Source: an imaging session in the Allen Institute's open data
# A visual cortex that beats five times a second when the mouse sits still

When this mouse sat still and a striped pattern began to drift across the screen, its primary visual cortex responded briefly and then went quiet. About a quarter of a second after the pattern appeared the neurons fired together, fell quiet, and fired again, roughly five times a second until the pattern ended. When the mouse ran, the same cells answered the same pattern with a steady response.

The beat involved nearly every recorded neuron, and its tempo depended on the stimulus. The cells reported the direction of motion almost as accurately while they were beating, but they reported contrast much less well. And in the resting animal a strong stimulus left the cortex, on average, less active than an empty screen did.

## The circuit and the experiment

Primary visual cortex (V1) receives signals from the eye through the thalamus, mainly in its middle layer, and passes them up to layers 2 and 3. Above these lies layer 1, whose few neurons are inhibitory. What V1 does with its input is known to depend on whether the animal is drowsy, alert or moving.

In this five-month-old male, neurons of all classes carried a fast calcium indicator, jGCaMP8s, concentrated in the cell body. The recording followed 2,316 neurons for 63 minutes in eight stacked planes, 400 µm wide and 45 to 322 µm deep. Judging by depth, they ran from layer 1 into the middle layers. Excitatory and inhibitory cells cannot be told apart here, though most should be excitatory. Activity is given as the percentage change in fluorescence (ΔF/F). Each plane was sampled about 11 times a second, but four pairs of planes were scanned in turn, so activity common to them can be followed four times faster.

The mouse had no task. It saw gratings drifting in eight directions, each for two seconds, with one second of grey between them. Alternating blocks varied contrast (5 to 80%, at a drift rate of 1 Hz) or drift rate (1 to 15 Hz, at 80% contrast). There were occasional blank trials, and six minutes of grey halfway through. The logged stimulus times were one second late throughout, and all times here allow for that.

The mouse ran in long bouts at about 30 cm/s on 524 trials and sat still on 533. As expected of V1, most cells distinguished the directions of strong gratings: 82% during running and 86% at rest. All measurements below come from this one session. The mechanisms are inferences.

## 1. The rhythm needs both a stimulus and a resting animal

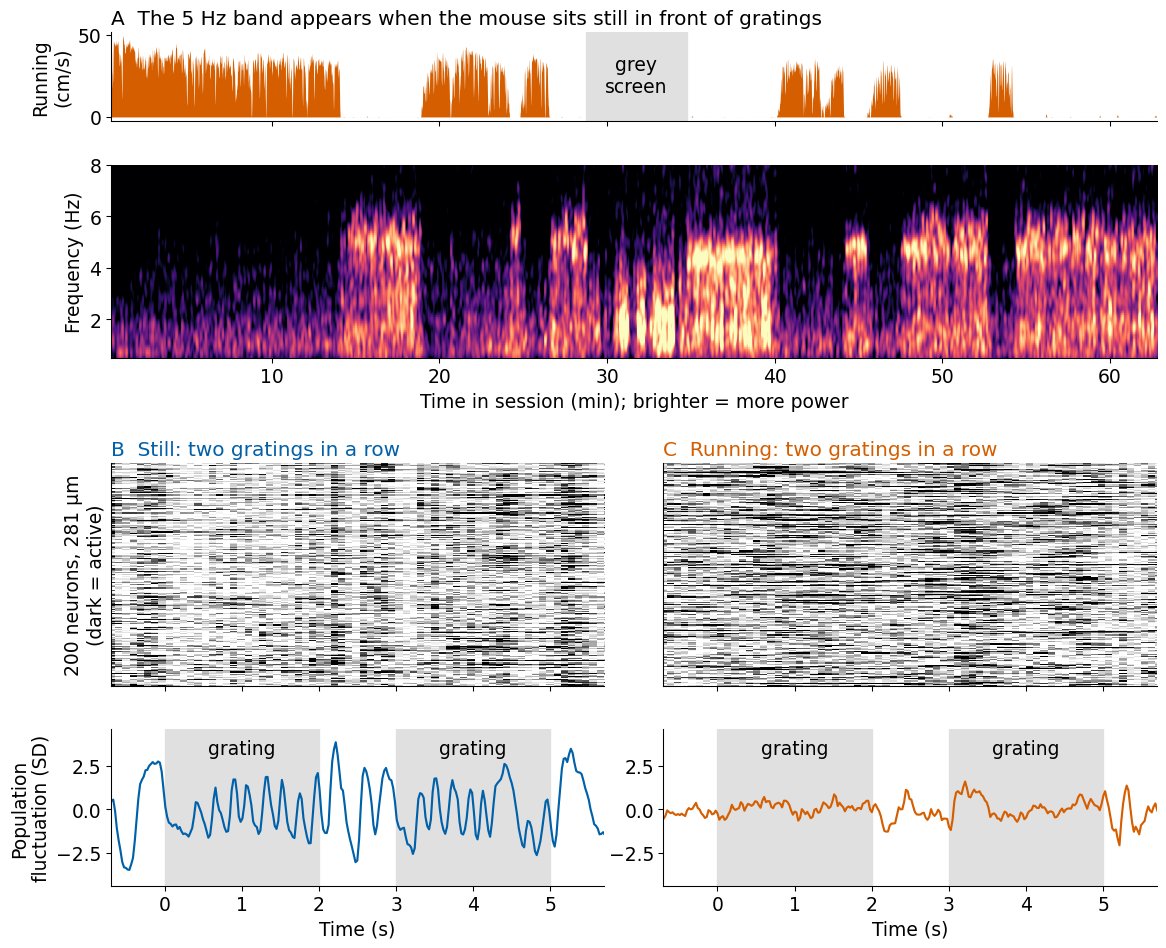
Call a trial rhythmic if the population's power between 3.8 and 6.5 Hz exceeds that on 99% of running trials. By this standard 443 of 517 gratings shown to the still mouse, or 86%, set the cortex beating. Median power in that band was 30 times higher at rest than during running. Even a 5% contrast grating was enough on 70% of trials.

Stillness alone did not produce the rhythm. During the six minutes of grey, which the mouse sat through, the population moved in slower, irregular waves of about 1 to 2.5 Hz, with no peak near 5 Hz. Only 19% of those stretches crossed the threshold, as did 3 of 16 blank trials. When a grating ended, power in the band fell about sixfold within the one-second gap.

The rhythm appeared in each of the six long rests, early and late, so it is not a product of drift over the hour. It took several seconds to return after a run. It occurred on 3 of 13 trials in the first six seconds after stopping, 8 of 12 in the next six, and about 85% after a minute. Fidgeting, common in those first seconds, may explain part of the delay: 90% of resting trials were rhythmic with the wheel motionless, and 57% when the wheel twitched.

Similar rhythms are known from electrical recordings. Einstein and colleagues (2017) described visually evoked 3–5 Hz oscillations that reduce the responsiveness of mouse V1 neurons. Nestvogel and McCormick (2022) tied such oscillations to the loop between thalamus and cortex and likened them to the human alpha rhythm. The gate here may be arousal, since the chemical signals that accompany movement take seconds to fade and are known to hold thalamic cells out of their bursting mode. But Einstein's oscillations occurred at both high and low arousal, and without pupil size this session cannot separate arousal from movement.

## 2. The stimulus adjusts the tempo but does not dictate it

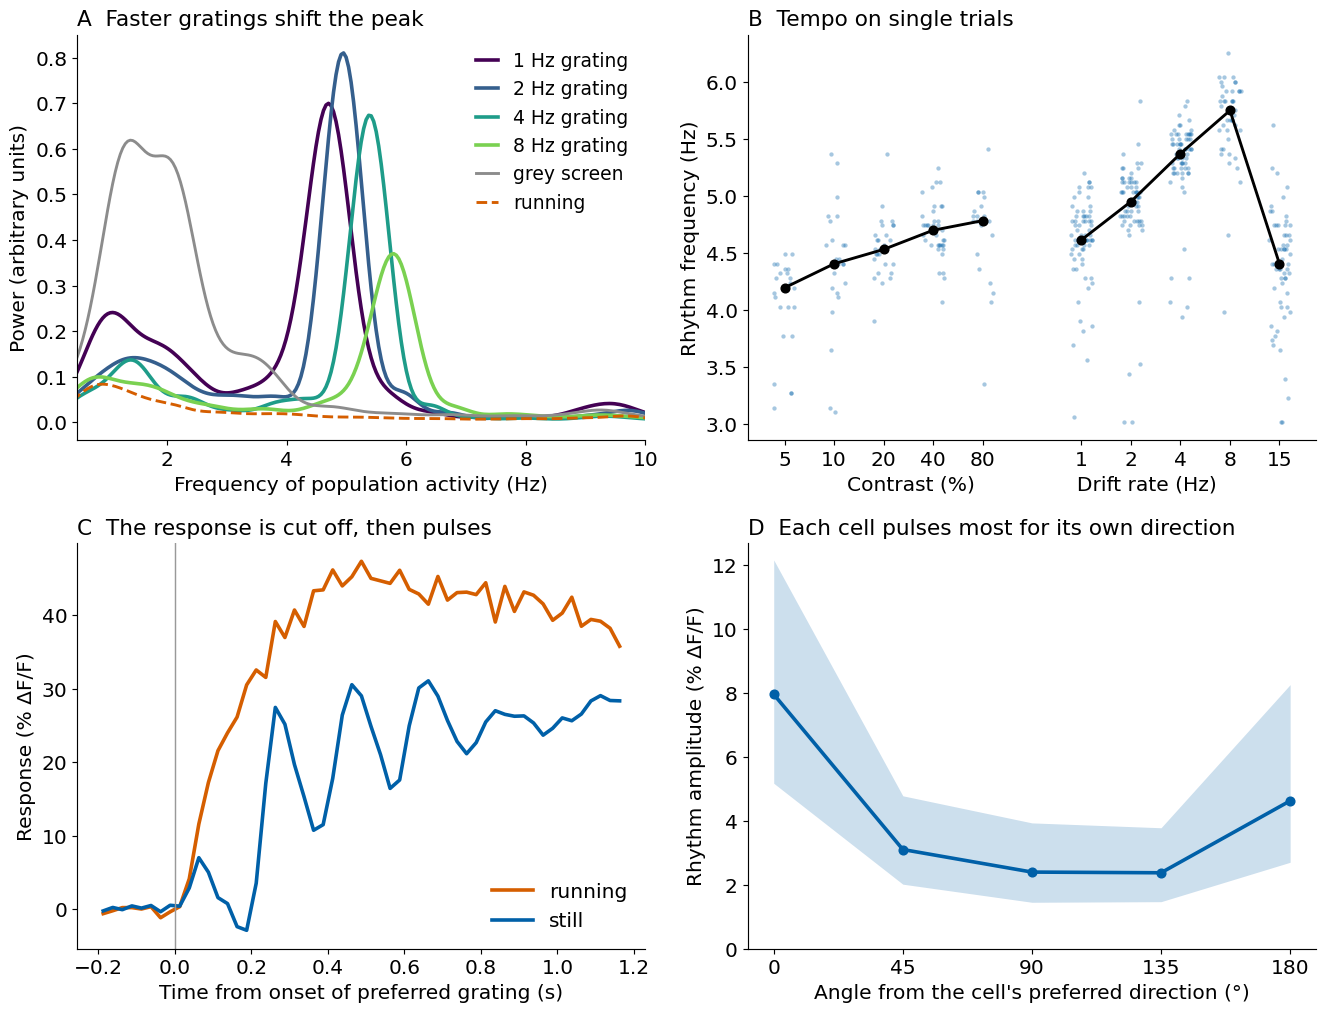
A drifting grating flickers at each point on the retina, so the cortex might simply have been following the flicker. During running it did so weakly: gratings drifting at 2, 4 and 8 Hz left small peaks at those frequencies in the population's activity.

At rest the cortex kept its own time (panels A and B). Gratings drifting at 1, 2, 4 and 8 Hz produced median rhythms of 4.6, 5.0, 5.4 and 5.7 Hz. Each doubling of the drift rate added only about 0.36 Hz. The 4 Hz grating is the telling case. It lies close to the natural frequency and might be expected to capture the rhythm, yet it pushed the rhythm further away. Only 5 of 67 rhythmic trials with that grating fell within 0.3 Hz of 4 Hz.

Contrast also raised the tempo, step by step, from 4.2 Hz at 5% to 4.8 Hz at 80%. At the fastest drift, 15 Hz, the tempo dropped back to 4.4 Hz, about the value for a faint grating. The rise and the final drop appeared in both drift-rate blocks, half an hour apart.

This is how an oscillator behaves when a steady input controls how quickly it recovers from each pause. My guess is that the tempo reflects the total drive arriving from the eye, which should grow with contrast and drift rate until the flicker becomes too fast to follow well. The pause could arise in the thalamus or in cortex itself. Gao and colleagues (2021) found that familiar stimuli evoke 5 Hz oscillations in V1 and reproduced them in a model of a recurrent cortical network. One session cannot say whether familiarity contributed here.

## 3. The cells share the timing, while each keeps its own tuning

The first cycle transforms the visual response (panel C above). In 514 strongly driven cells, the preferred grating produced a smooth climb during running, reaching half its plateau in about 0.14 s. At rest the response began at about the same moment and peaked briefly near 0.06 s. It was then cut off, and by 0.19 s even these cells, looking at their best stimulus, had dropped just below their starting level. They returned in pulses at 0.26, 0.46 and 0.66 s. The resting cortex therefore took about a tenth of a second longer to reach half its plateau.

Fully 99% of neurons were locked to the rhythm measured in other cells, against 1% expected by chance. Of these, 97% peaked within an eighth of a cycle of the population, and only three cells peaked in the opposite half of the cycle. No sizeable group fired in the pauses. If inhibitory neurons enforce the silence, they probably do it by firing with each pulse and leaving a slow inhibition behind.

The pulses grew with depth. Their median amplitude was 0.8% ΔF/F in layer 1, 1.5% at 87 µm and 4.0% in the two deepest planes. Relative to each cell's own variability, the amplitude doubled from top to bottom. That fits a rhythm entering from below, although the timing, near the limit of resolution, is less tidy: the plane at 205 µm led, about 20 ms ahead of the top planes and 14 ms ahead of the deepest.

A signal this widespread could be brain movement, or glow from the surrounding mesh of fibres. Movement should brighten some cells while dimming others, which did not happen. The rhythm was 1.7 times larger in cell bodies than in their surroundings, and 86% of cells kept it when the surrounding signal was removed in full. Most decisively, it was tuned (panel D, median and middle half of cells). In 665 well-tuned cells its amplitude was 8.0% for the preferred direction and 2.4% for the perpendicular one, while the surrounding signal barely differed. Background light may inflate the 99%, but it cannot explain this tuning. The network appears to decide when cells may fire, and each cell's own inputs decide how much.

## 4. Strong gratings lower the average activity of the resting cortex

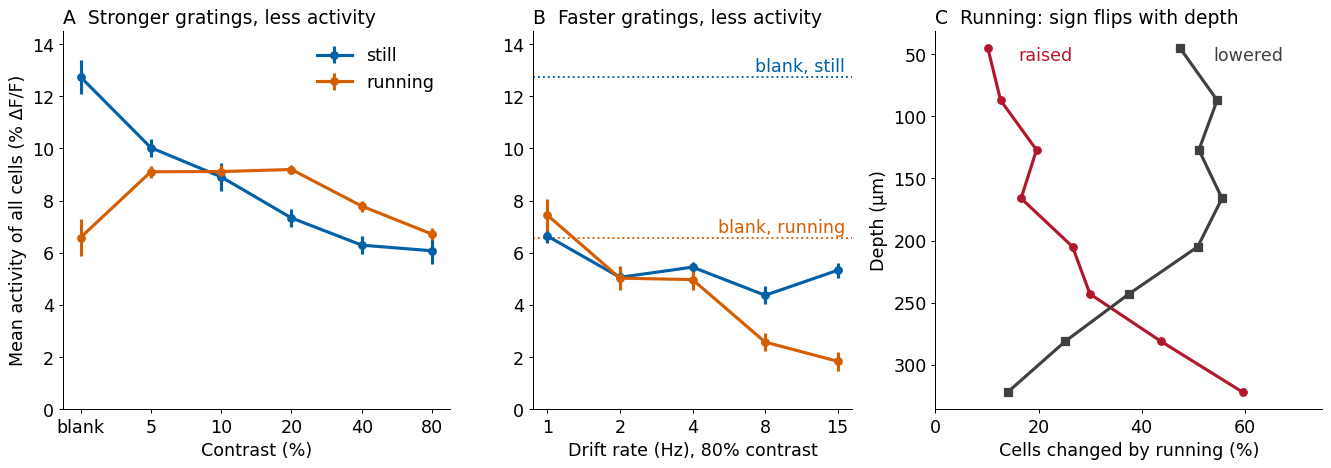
In the resting mouse, mean activity fell with every step in contrast (panel A). It was 12.7% on blank trials, 10.0% at the faintest contrast and 6.1% at the strongest. A slow, strong grating, taken across all directions, lowered the activity of 43% of cells relative to the preceding grey and raised it in 9%. With gratings at 8 or 15 Hz, 65% of cells were suppressed. The suppression was also plain in raw fluorescence and in inferred firing events.

Part of this difference is a rebound between gratings. Activity during the long grey period averaged only 8.9%. Against that steadier baseline the slow, strong grating still lowered 42% of cells but raised 23%, and at 87 and 127 µm the mean did not fall.

Running changed the picture mostly by quietening activity on the ten blank trials, to 6.6%. Faint gratings now raised mean activity to about 9%, but an 80% grating brought it back to 6.7%. In the running animal, then, a faint pattern produced more total activity than a bold one. The fastest gratings drove the mean down to 1.8% (panel B).

The 59 cells in layer 1 were especially consistent. During running, 46 were more active for faint than for strong gratings, and only one showed the reverse. Their mean activity was 8.3% on both blank and 5% trials and 1.1% at full strength. As a group they were switched off by contrast, with no net excitation by faint patterns.

The rhythm might seem the obvious cause of the suppression, but fast gratings did not need it. At rest, 8 and 15 Hz gratings that failed to start the rhythm left the cortex even quieter, at about 2% against 6%. With slower gratings the few trials without a rhythm were, if anything, more active, so there the pauses may contribute. Another probable cause is inhibition recruited by large, strong patterns. Surround suppression in mouse V1 grows with contrast (Ayaz and colleagues, 2013). Millman and colleagues (2020) found that somatostatin interneurons respond at high contrast, whereas the VIP interneurons that inhibit them respond at low contrast.

## 5. During gratings, running tends to quieten shallow cells and excite deep ones

Running is usually said to amplify V1, and for preferred stimuli it did. In 1,002 tuned cells, activity during a slow grating in the preferred direction rose from 24% at rest to 35% during running. For the perpendicular direction it stayed near 4%.

Taken over all gratings, however, running significantly raised the activity of 28% of cells and lowered that of 43%, leaving the population mean almost unchanged. These were stable traits: a cell's running effect in one block predicted its effect in another, with correlations of 0.68 to 0.79.

The sign depended on depth (panel C above). Between 87 and 205 µm, running lowered 53% of cells and raised 19%. At 322 µm it raised 60% and lowered 14%. The balance tipped near 250 µm in the pooled data, and the gradient was present in all three blocks that allowed the comparison. The surrounding tissue showed the same gradient, but a weaker version remained in the cells when that signal was removed in full. The deep gain needed a suitable stimulus: running lowered mean activity at every depth on blank trials, and at all but the deepest with fast gratings.

One plausible account is that running strengthens the thalamic drive to the middle layers while also increasing inhibition above them. Pakan and colleagues (2016) found that running during visual stimulation activates all three major classes of V1 interneuron. Under that inhibition, only shallow cells well matched to the stimulus would gain.

## 6. Direction survives the change of state, but contrast is blurred

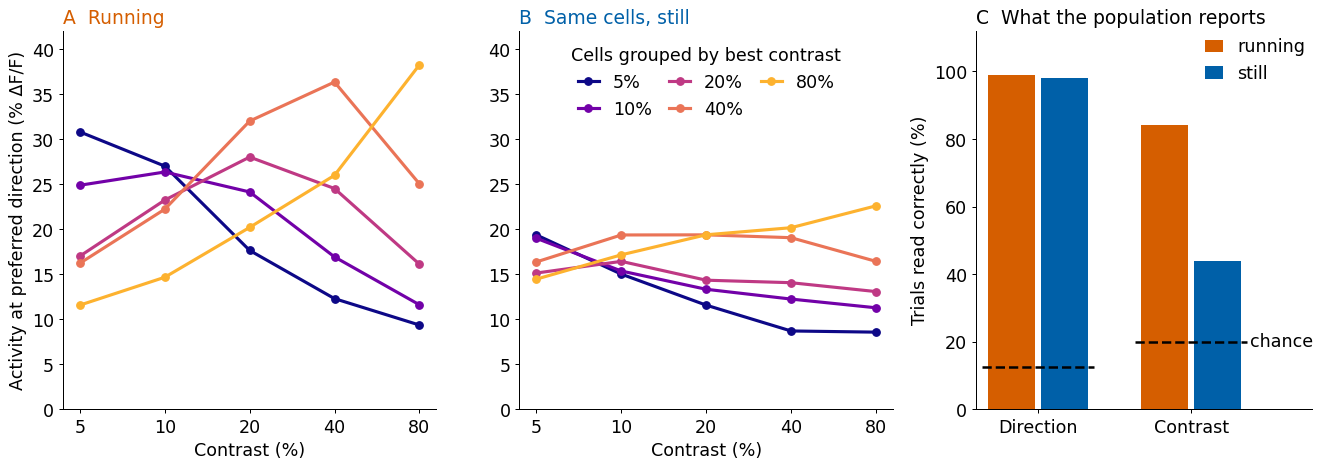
During running, cells divided the contrast range among themselves. Of 1,750 cells with reliable responses in the first block, 18% preferred 5% contrast, and 15%, 16% and 19% preferred the three intermediate steps. Only 32% preferred the strongest grating. Each group peaked at the same contrast when tested again more than half an hour later (panel A), and about 80% of single cells stayed within one step. Cells that preferred the faintest grating reached 31% ΔF/F for it, compared with 17% on blank trials and 9% for the strongest grating. Millman and colleagues reported many low-contrast cells in layer 2/3. Here, cells preferring 5 or 10% made up roughly a third of responsive cells at every depth below layer 1.

At rest, within the same later block, the curves flattened (panel B). The cells that preferred strong gratings rose from 12% to 38% across the contrast range during running, but only from 14% to 23% at rest. The cells that preferred 20% contrast lost their peak. Choosing cells on resting trials recovered larger responses and some tuning, but the curves were still shallower than during running.

The consequence shows in what a single trial reveals (panel C). With equal numbers of trials, a simple readout of the population identified which of five contrasts had been shown on 84% of held-out running trials and 44% of resting trials, where chance is 20%. It identified direction on 99% and 98%.

Given the whole session to learn from, the readout got direction right on all 443 rhythmic trials, and random sets of only 100 cells scored 92% in both states. Within the later contrast block such sets showed a small cost of rest, 87% against 94%. A readout trained only on running trials still named the direction of 5% contrast gratings at rest 91% of the time. The rhythm therefore does not disconnect V1 from the eye.

My guess is that each pulse is a nearly all-or-none event, which recruits the appropriately tuned cells whether the trigger is weak or strong. Some information about stimulus strength would then move from the size of the response into its tempo. But almost all resting trials were rhythmic, so the blurring could belong to rest itself.

## 7. One grating leaves little fatigue for the next

Cortical cells commonly respond less to a repeated stimulus. These did not, across a one-second gap. When a strong grating was followed by one in the same direction, the cells it drove were 9% more active than after a perpendicular grating (95% interval, 4 to 14%). Running and resting trials agreed, and the grating two trials back had no detectable effect. The same cells were already about 6% higher just before the repeat began, so lingering calcium or lingering firing may explain much of the increase. The firm conclusion is that no net direction-specific fatigue was visible.

The previous grating did shape the gap that followed it. During running, activity in the gap sank to 3.1% after a strong, slow grating, compared with 7.7% after the faintest. At rest, it rebounded to almost 12% after the fastest gratings, compared with 7.5% after the slowest. Inhibition that outlasts excitation could explain the dip, and release from suppression the rebound. Yet the tempo of the next rhythm was unrelated to the previous grating's contrast or drift rate. Each new stimulus appeared to restart the oscillator and set its pace afresh.

## What this session suggests

This patch of V1 held one code for direction and ran it in two modes. In the running mouse, responses were prompt and continuous, and different cells marked different contrasts. In the resting mouse, a stimulus damped a busy background and the tuned cells answered in shared pulses. An average over the two-second stimulus would show the second mode only as a somewhat weaker response.

How typical this is remains open. The rhythm may be unusually strong in this animal or this mouse line, and no electrical recording was available to compare it with known normal or abnormal rhythms. Whether the mouse sees differently while its cortex is beating is also untested. The results predict that it would judge direction well, but a little later, and judge contrast poorly.

